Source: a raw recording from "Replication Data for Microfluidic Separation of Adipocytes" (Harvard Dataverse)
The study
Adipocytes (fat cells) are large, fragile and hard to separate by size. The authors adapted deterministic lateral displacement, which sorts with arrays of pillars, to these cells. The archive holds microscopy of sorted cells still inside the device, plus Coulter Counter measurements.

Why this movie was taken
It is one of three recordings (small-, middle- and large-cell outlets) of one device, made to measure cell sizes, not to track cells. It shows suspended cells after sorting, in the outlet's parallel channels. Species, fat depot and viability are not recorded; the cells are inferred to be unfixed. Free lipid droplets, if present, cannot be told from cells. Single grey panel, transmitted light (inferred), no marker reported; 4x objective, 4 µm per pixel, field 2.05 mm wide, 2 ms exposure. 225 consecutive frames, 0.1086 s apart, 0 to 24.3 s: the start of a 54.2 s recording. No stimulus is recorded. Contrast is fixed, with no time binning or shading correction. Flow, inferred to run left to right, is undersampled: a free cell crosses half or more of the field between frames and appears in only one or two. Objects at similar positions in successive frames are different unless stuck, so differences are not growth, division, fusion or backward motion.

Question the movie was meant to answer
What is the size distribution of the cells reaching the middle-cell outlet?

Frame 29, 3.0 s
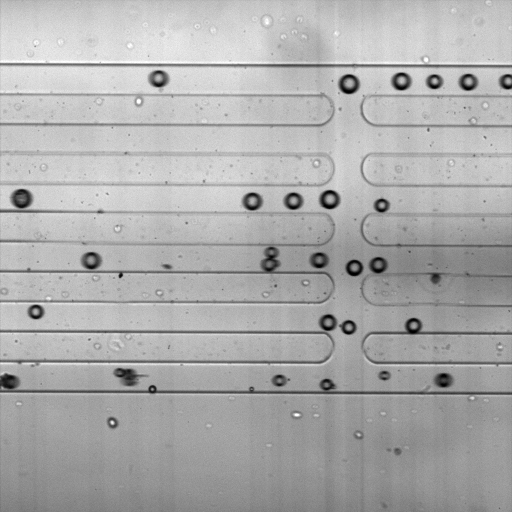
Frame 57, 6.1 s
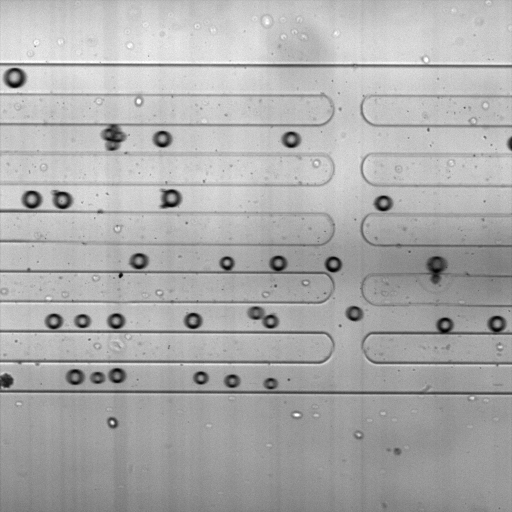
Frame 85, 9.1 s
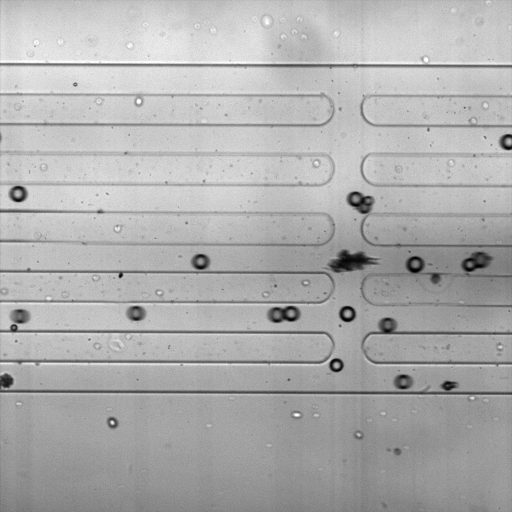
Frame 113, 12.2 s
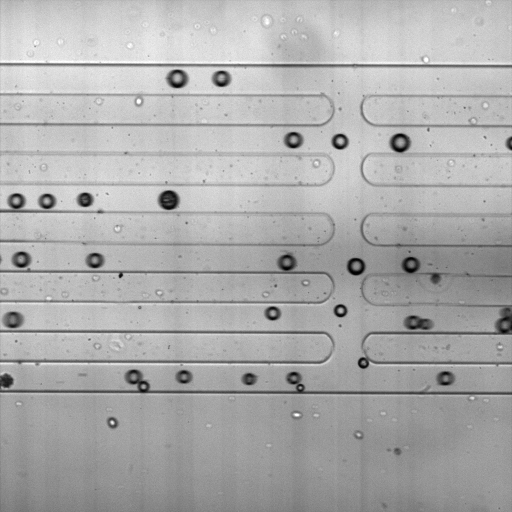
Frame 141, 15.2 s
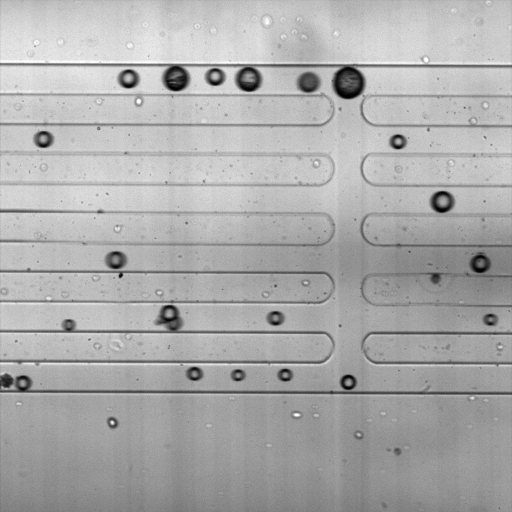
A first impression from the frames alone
Evenly grey bodies usually sit just behind a very large body, not just ahead of it. The notes record that grey bodies accompany large ones, but not the direction. In the frames shown, the grey body lies immediately upstream of a large one at 2.7, 11.7, 13.1, 15.2, 17.1, 17.8, 19.5, 24.1 and 24.3 s. At 19.3 s one lies between two large bodies, so either could be its partner. A cell state merely common among large-cell preparations would not predict a side. A trailing bias suggests an interaction: a body that nearly fills the channel lags the fluid, and a follower catching up may be pushed toward the floor or ceiling and lose its bright centre. Shedding of a damaged or emptied cell from the large body is a less likely alternative. Grey bodies without large company in the third and fourth channels (20.3 and 20.7 s) show this cannot explain all of them.

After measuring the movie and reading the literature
Dull grey bodies trail channel-filling fat cells
In one lane of a cell sorter, 11 of 16 channel-filling bodies, taken to be fat cells, had a dull grey body close behind and none had one close ahead; slow large bodies gathering a queue probably explain the side, but why these followers look grey is untested.

What could not be tested comes first: the recording has one focal plane and no viability dye, so why some bodies are grey is not shown. In the middle outlet itself no lag of large bodies was resolved. And the preference for grey followers did not repeat in the large-cell outlet.

What is seen is narrow but clear. In the top lane of the middle outlet, 11 of 16 bodies that nearly span the channel had a grey body within 90 px behind, and none had one ahead. As bodies, grey were 12 behind and 0 ahead, clear-centred 4 and 4. Leaders only slightly smaller, 24 to 32 px, showed no such bias, so the claim covers only the largest bodies in one lane of one recording, and the size cut was chosen after the fact. Reading flipped crops by eye agreed, 12 to 2, on overlapping cases.

The side has an ordinary explanation. In the straight top lane of the large outlet, the biggest bodies step 295 px a frame while those of 20-24 px step 356 px, and neighbours press against their rear, 22 behind and 2 ahead (pictures). Most of those followers are clear or dark, 11:1 and 6:1. The first reader said clear neighbours with the same bias would mean simple queueing; in that movie they do. In the middle outlet, clear bodies show no bias at 90 px but lean behind at 125 px, 9:4. Direct catching up was not shown: grey gaps closed in three pairs, opened in two, and clear pairs closed as well.

The grey look may be defocus. The outer rim of grey bodies, measured across the flow to avoid motion blur, falls off over 1.88 px against 1.31 px for clear ones. A follower pressed onto a slow body could be moved up or down. But grey bodies also travel alone, and free lipid droplets have been described as flat-looking, so a body type or damaged state that joins the same queue remains possible.

Raw single frames were used, so averaging did not make the pattern; projection could make a body grey but not choose its side. The archive record does not mention it, and the paper is not out. The nearest work opened is a simulation of trains around a slow infected red cell. Queueing behind a slow member is thus known in kind; only the selective grey followers would be new, and I give that 0.25. The remaining 30 s of recording and a focal series would decide.

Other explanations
1. Pure queueing, grey incidental (about 0.2): for, the large outlet, where clear and dark followers trail as strongly (11:1, 6:1), the outcome the first reader named as refuting; also clear 9:4 at 125 px. Against, grey 12:0 v clear 4:4 near the largest middle-outlet bodies.
2. Grey is a cell state or body type (damaged, free lipid) that also queues (about 0.3): for, grey bodies travel alone (6 isolated in the top lane; 53 in the fifth lane, where grey is no commoner near neighbours, p=0.69). Against, nothing decisive; a soft rim could also be a property of the body.
3. Shedding by the large body (about 0.03): no separation seen.
4. Optical shading by the large body (about 0.02): clear bodies lie equally close, ahead and behind (frames 26, 223, 135).
The first three and the depth account are alternatives for the grey look; queueing can accompany 2 or depth.

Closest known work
Nearest: PMC5937607 (passages opened), a simulation in which a stiff, slower malaria-infected red cell shares a train with healthy cells and raises local cell density, in one case in the upstream zone. Same: a slow member gathers others in a confined lane. Differs: simulation, stiffness not size, red cells, accumulation not only upstream, no change of look.
PMC10725893 (passages opened): pillar sorting of marrow adipocytes at 20 mbar; no follower order in the passages read.
PMC6224185 (passages opened): free lipid droplets look "flat" with thinner contours beside adipocytes; static images.
Left as new, if it holds: the grey look of the followers and its restriction to the largest leaders.

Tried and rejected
Size lag in the middle outlet: null. Closing gaps as evidence of catching up: mixed, controls close too; gap values for touching pairs 108/109 and 66/67 invalid. Grey bias for leaders of 24-32 px: absent. Sideways shift: none. First large-outlet count (24:2) included repeat sightings of slow bodies; corrected to 22:2. Watershed can split elongated bodies, so large-large neighbours are left out. First rim-sharpness measure mixed in about 6 px of motion blur along the flow and a second mixed in the inner rim; replaced by outer rim across the flow. Lower middle-outlet lanes: too few large bodies; row windows in a check miss parts of lanes 3, 4 and 6. Overlap as proof of depth: not used, the overlap is within blur.
Artefact check: raw frames, no averaging. Projection can make depth look like greyness, but cannot choose a side. Undersampling is handled by counting each leader once. The excerpt is 24.3 of 54.2 s.

